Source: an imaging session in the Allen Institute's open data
# Large gratings of middling stripe width barely raise upper-layer activity in the visual cortex of a resting mouse

One might expect visual cortex to answer most strongly to stripes of middling width and to fade for very coarse or very fine ones. In this mouse, the summed activity of upper-layer excitatory cells did the opposite. While the animal sat still, large coarse gratings and large fine gratings raised it, but a grating in between left it almost where it had been on a blank screen. The cells could see that grating. A small patch of it drove them well, the large version drove them once the mouse ran, and even at rest the pattern of active cells gave away its orientation almost without error.

Middling stripes fell in a gap between coarse-tuned and fine-tuned cells, and the few cells they excited were nearly offset by others they suppressed. Cells only 100 µm apart in depth also tended to prefer different stripe widths, and about one cell in nine worked mainly in the pauses between gratings. All measurements come from one session in one mouse. Inhibition was never measured, so the mechanisms are inferences.

## The circuit and the experiment

Layer 2/3 of primary visual cortex combines input from layer 4 and the thalamus with signals from neighbouring cortex, and passes the result to higher visual areas. Its excitatory cells are known to be held back by stimuli that extend beyond their receptive field, the small part of the scene that excites them. This is called surround suppression, and inhibitory cells containing somatostatin contribute to it (Adesnik and colleagues, 2012). A second inhibitory class, the VIP cells, inhibits the somatostatin cells.

The mouse was a four-month-old female whose upper-layer excitatory cells, marked by the gene Cux2, made the calcium indicator GCaMP6f. A two-photon microscope followed 915 cell bodies about 11 times a second. They lay at four sites, each imaged at about 150 µm (569 cells) and 250 µm (346 cells) below the surface. One site looked near the centre of the screen, one at the top of the mapped region, and two at its side edge, about 40 degrees from centre.

There was no task. For ten minutes, small patches of drifting stripes appeared at 81 positions. Then came 1,500 large drifting gratings, each lasting one second and followed by 1.25 seconds of grey. These combined four orientations (each drifting one way only), five drift rates (1 to 15 cycles per second) and five spatial frequencies, from coarse (0.02 cycles per degree) to fine (0.32). The mouse ran during 515 gratings and was still during 920. The stimulus log ran about a second late, and all times here allow for that.

Three quarters of the cells (690) distinguished among the gratings, and half (453) responded according to patch position. The latter count fell to 268 after removing all light from the neuropil, the mesh of axons and dendrites around each cell, though that probably removes too much. The 495 most repeatably tuned cells were narrowly selective: typically only four of the 100 gratings drove one to more than half its peak. Population activity identified the exact grating on 74% of held-out trials, where chance is 1%.

Population responses below are given in standard deviations (s.d.) of each cell's own signal. They are small because most cells ignore most gratings.

## At rest, middling stripes fall between two groups of cells

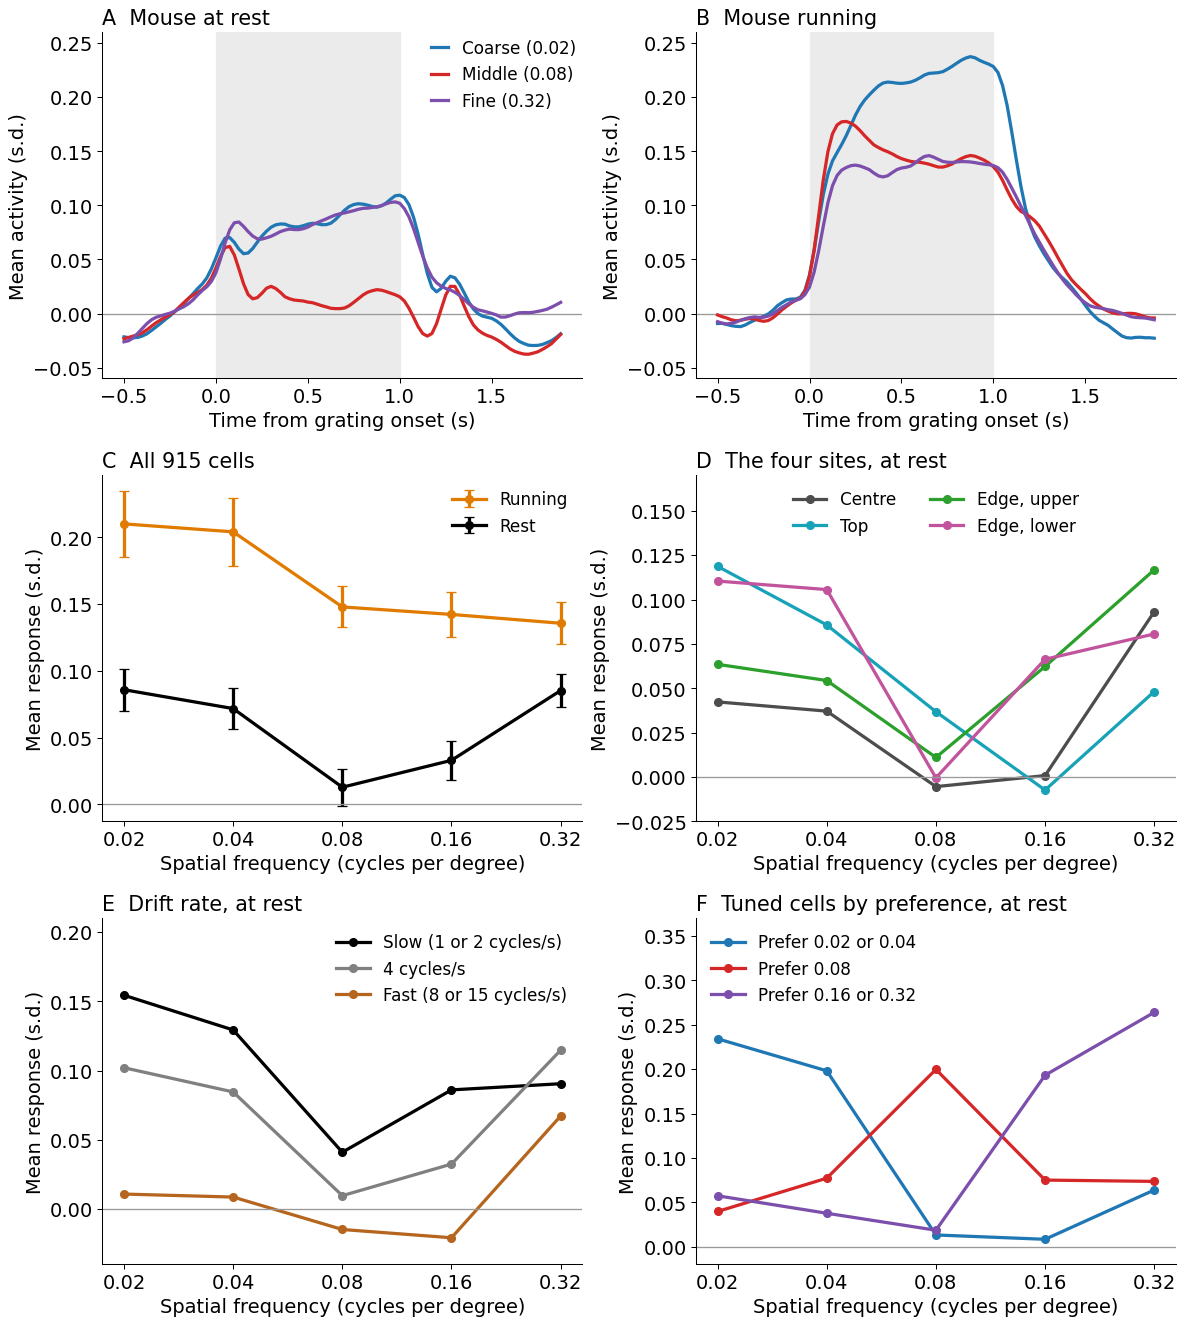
With the mouse still, the mean response was 0.085 s.d. for the coarsest gratings and 0.082 for the finest. At 0.08 cycles per degree it was 0.011, indistinguishable from zero (panel C; bars are 95% intervals). All four sites had such a dip, with its floor at 0.08 in three and at 0.16 in the fourth (panel D).

Drift rate mattered as much as stripe width. At 1 or 2 cycles per second, middle gratings gave 0.04 s.d. against 0.15 for the coarsest. At 8 or 15, even coarse gratings gave almost nothing, and only the finest raised activity (panel E).

The dip opened quickly. For the first 0.15 seconds, activity was similar under all five frequencies, partly because it was already climbing during the grey. Within 0.3 seconds it had collapsed under the middle grating, and it stayed down until the grating ended (panel A; shading marks the grating).

Behind the flat average, some cells rose and others fell. For equal numbers of resting trials, the coarsest gratings excited 291 cells and suppressed 73. The finest excited 294 and suppressed 39. The middle gratings excited only 135 and suppressed 119. Yet the population reported the orientation of a middle grating correctly on 99% of resting trials. Its exact identity, including drift rate, was harder to read: 57% correct, against 81% for the coarsest.

About four fifths of the drop from coarse to middle came from smaller rises, and only one fifth from deeper falls. Cells tuned to the middle answered it nearly as well as coarse-tuned cells answered the coarsest, 0.20 against 0.23 s.d. But they made up only 14% of the repeatably tuned cells, and the coarse-tuned and fine-tuned groups hardly responded to it (panel F).

The dip appeared in each third of the hour. It was as deep within 45 seconds of a run as after longer rests, which argues against drowsiness. The mapping patches also had a frequency of 0.08, so lingering adaptation to them is a rival explanation. But the dip did not fade, and it was present at an orientation the patches never had. It was, however, weak for one of the four orientations.

The dip is also prominent in the neuropil, whose light leaks into each cell's signal. With all of that light removed, the coarsest, middle and finest gratings excited about 190, 135 and 140 cells, and the middle ones no longer suppressed the most. Large calcium transients then occurred in 3.0% of cells per coarse grating, 2.1% per middle grating and 2.4% per fine one, against about 2.0% in a similar stretch of grey. So the cell bodies share the dip, but its fine-side recovery is weaker than the average suggests, and comes mainly from the deeper cells.

The gap could be inherited from the cells' inputs. Or it could be carved by inhibitory cells that pool over a wide area and are driven best by middling stripes, keeping would-be responders silent. There is a parallel in contrast: weak gratings favour VIP cells, whereas strong ones favour somatostatin cells (Millman and colleagues, 2020). That fine stripes act like faint ones in this circuit is a guess.

## A small patch succeeds where the large grating fails

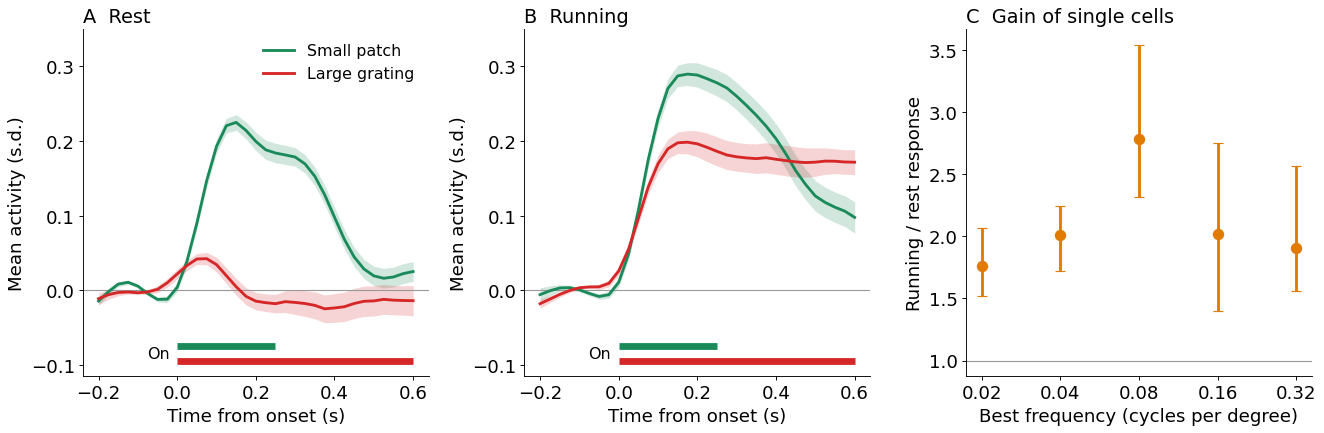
The mapping patches had the same spatial frequency, drift rate, contrast and orientations as some of the large middle gratings. At rest, a patch on a site's receptive fields raised activity by 0.20 s.d. in the window from 0.1 to 0.35 seconds. The large grating changed it by −0.01 (panel A; bands are standard errors).

Removing all neuropil light erased this average patch response, but large transients in the cell bodies kept the difference. They occurred in 2.2% of cells after a patch, 1.0% after the large grating and 0.8% on grey. The patch's advantage was clear at three sites and slight at the top site, whose receptive fields lay partly beyond the mapped region.

The cells therefore do receive excitation at this frequency, and extending the stripes across the screen takes most of its effect away. That is the signature of surround suppression. Whether it causes the dip is open, because no patches were shown at other frequencies, and the patch outdid large coarse and fine gratings too (0.04 and 0.10 s.d.). Patches also came earlier in the session and in a faster stream, and only 25 resting trials of the large grating matched them.

## Running doubles responses and brings the middle back

During running, the mean response to middle gratings rose from 0.011 to 0.149 s.d. The large grating now produced about two thirds of the patch response, 0.19 against 0.28 (panel B above).

Single cells gained as well. Among the 495 repeatably tuned cells, the response to preferred gratings typically doubled, and 79% of cells increased. The 70 cells that preferred 0.08 cycles per degree gained most, 2.8-fold against 1.9-fold for the others (panel C), and they led at each of the four sites. The gain tracked the running bouts themselves and was similar early and late in the session. But 9% of cells lost more than half their response.

Running is known to weaken surround suppression in mouse visual cortex (Ayaz and colleagues, 2013), which would favour the middle-tuned cells if they are the most suppressed at rest. Two observations keep this from being the whole account. Running added a similar amount, 0.11 to 0.14 s.d., at each of the four lower frequencies, so coarse gratings still beat middle ones. And when activity is measured as a plain level, without subtracting what preceded the stimulus, the patch kept the same lead over the large grating in both states. A general boost in drive could explain much of the effect. Other work likewise finds that running increases somatostatin cell responses to large stimuli, which a simple release from inhibition would not predict (Dipoppa and colleagues, 2018).

The finest gratings gained least in the population average, only 0.05 s.d., and cells preferring them gained no more than other cells. This mouse thus did not show the special boost to fine detail reported by Mineault and colleagues (2016). Pupil size was not available, so running cannot be separated from arousal.

## Deeper cells prefer finer stripes

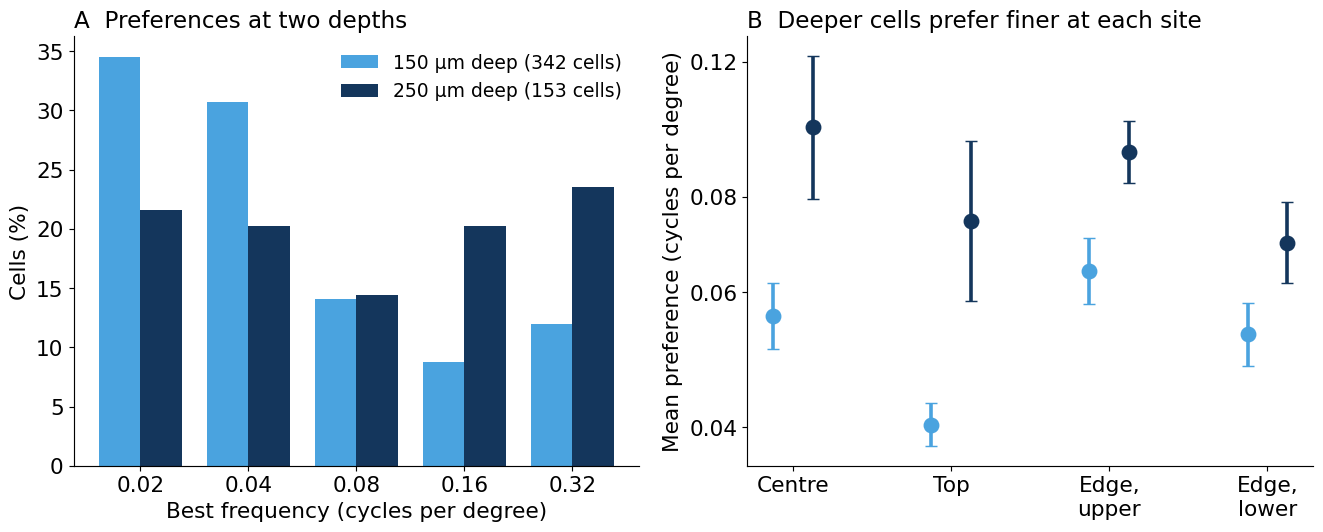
Layer 2/3 is often treated as one population, but its two depths differed here. At 150 µm, 21% of repeatably tuned cells preferred one of the two finest frequencies. At 250 µm, 44% did. The mean preference moved from 0.051 to 0.085 cycles per degree.

The shift had the same direction at all four sites, ranging from 0.4 to 0.9 octaves and averaging 0.65, where an octave is a doubling (panel B; bars are standard errors). Preferred drift rate differed little, so the deeper cells preferred slower motion across the screen, about 28 degrees per second against 60.

The difference held at rest and during running, in both halves of the session, and with all neuropil light removed. Shuffling cells between depths within a site never reproduced it. Deeper cells gave less repeatable signals, and allowing for that left about half an octave. Among the 128 most reliable cells the shift was smaller and not significant, but only 14 of those were deep.

The deeper cells were also less strict about orientation. A grating at right angles to the best one evoked 18% of their best response, against 5% in the upper cells. Removing all neuropil light shrank these figures to 6% and 1%, so their order is more trustworthy than their size. Orientation selectivity is known to decline with depth even within layer 2/3 (O'Herron and colleagues, 2020).

The resting dip was also more complete near the surface. Upper cells averaged zero for both 0.08 and 0.16 cycles per degree, while deeper cells kept responses of 0.03 and 0.08 s.d. One guess is that deeper cells, lying nearer layer 4, inherit more fine-grained input, whereas upper cells pool more widely and feel the surround more. If so, part of their taste for coarse stripes may simply be what survives suppression, and small stimuli might reveal different preferences.

## One cell in nine works in the pauses

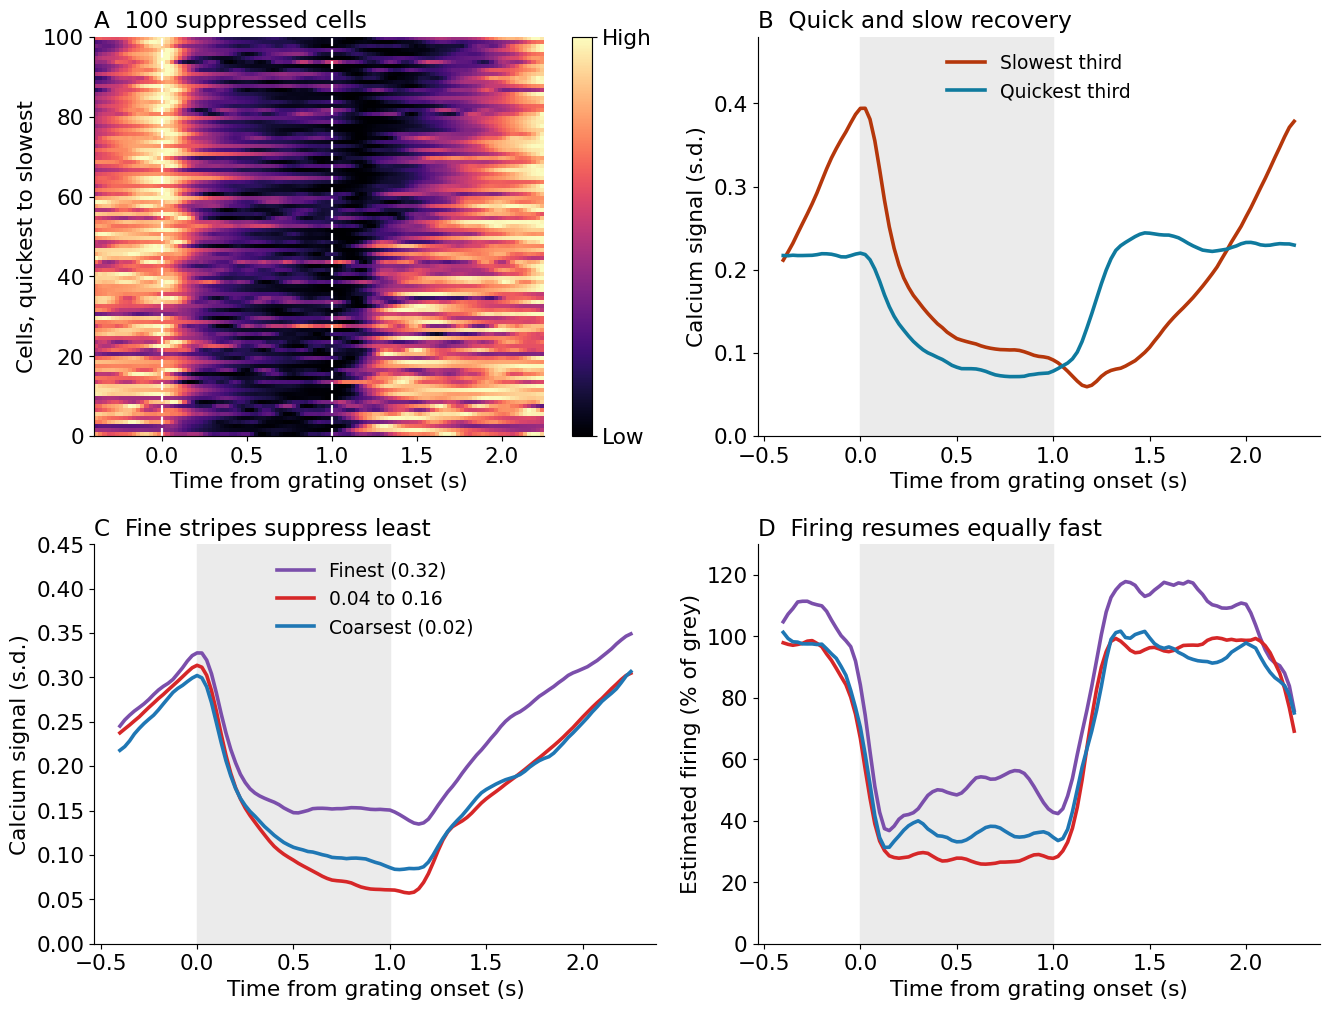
About one hundred cells, 11% of the total, were consistently more active on grey than during gratings. Randomly timed pseudo-stimuli produced at most ten such cells. Of 72 identified from the first half of the gratings alone, 71 were still suppressed in the second half. Suppressed cells occurred at every site and both depths, and nearly all were suppressed both at rest and during running.

Their activity fell halfway within about 0.2 seconds of grating onset, and their firing, estimated from the calcium signal, dropped to roughly 36% of its level on grey. The suppression was broad: a typical cell was pushed down by 79 of the 100 gratings. Only about one in five responded according to patch position, and they kept about 85% of their grey firing through the stream of patches. It seems to take a large pattern to quieten them.

Suppression was deepest for the three middle frequencies, nearly as deep for the coarsest and shallowest for the finest (panel C). The population's dip remained when these cells were left out.

The cells recovered at a range of speeds (panel A, one row per cell, with dashed lines at grating onset and offset). The quickest third rebounded, reaching halfway 0.25 seconds after the grating ended. The slowest third reached halfway at about 0.85 seconds, and were still rising when the next grating cut them off (panel B). Recovery speed was a lasting trait of each cell, correlating at 0.78 between the two halves of the grating series.

The simplest mechanism is a spontaneously active cell that receives broadly tuned inhibition and little excitation from large gratings. VIP cells show similar ramps between familiar images (Garrett and colleagues, 2020), and a few of these cells might be inhibitory cells labelled by accident. Nothing in the recording establishes their type.

## The last grating shapes the pause but hardly the next response

The suppressed cells stayed more active throughout the pause after the finest gratings than after middle ones. They started from a shallower trough but did not recover faster. From either trough, their calcium signal took about 0.6 seconds to complete half its climb (panel C above). Their estimated firing was halfway back in about 0.2 seconds and then held level (panel D; the estimate blurs timing, hence its early fall). Much of the average climb is therefore probably calcium building up, although the slowest cells' firing did ramp.

A ramp that lasts until the next stimulus looks like anticipation, but it may be simple recovery. In the minute of grey that ended the session, with the mouse running, the cells' mean activity was about what it had been at the end of an ordinary pause. The climb also occurred when the mouse was still. Huang and colleagues (2026), who varied the pauses, concluded that ramps in passively viewing mice reflect relaxation from the last stimulus.

Here the pauses never varied, so learning of the rhythm cannot be excluded. The climb was about half its final size over the first ten gratings, and in the slowest cells it stayed small over the next forty. And the running mouse fell into step with the display. It slowed from 37 to 29 centimetres per second on each cycle, with most of the slowing coming before the grating appeared.

About a second into the pause, the population's estimated firing still revealed the previous spatial frequency on 40% of trials, where chance is 20%. Slowly fading calcium may account for part of this. Once the next grating arrived, the figure fell to 25%.

The size of the next response scarcely changed. Repeating an orientation altered responses to preferred gratings by +1% (95% interval −3 to +5). Repeating a spatial frequency altered them by −3% (−7 to +2). Responses were 6% larger after another preferred grating, but also larger before one, which suggests slow swings in excitability. Whatever fatigue one second of stimulation causes in these cells seems to clear within 1.25 seconds.

## Preferences hold through the hour

Among 651 tuned cells outside the suppressed group, response profiles from early and late repeats, about 28 minutes apart, had a median correlation of 0.52. Profiles from randomly mixed repeats correlated at 0.55. Nearly all the disagreement between early and late was therefore trial-to-trial variability.

A cell's best orientation matched in 59% of early-to-late comparisons and in 61% of comparisons between alternating repeats. Only 3% of cells changed beyond a threshold that 1% would cross by chance. A readout trained on one end of the session identified 66% of gratings at the other end, against 70% when training and test trials were interleaved. Even this small loss may be partly optical, since the deeper fields dimmed by up to 17%.

Each cell's preference thus behaves as if fixed by its connections on this timescale, while the strength of its answer depends heavily on stimulus size and on whether the mouse is running. In this cortex, total activity was a poor guide to what the cells knew. The gratings that raised it least were still reported almost perfectly in orientation, by a smaller set of cells.

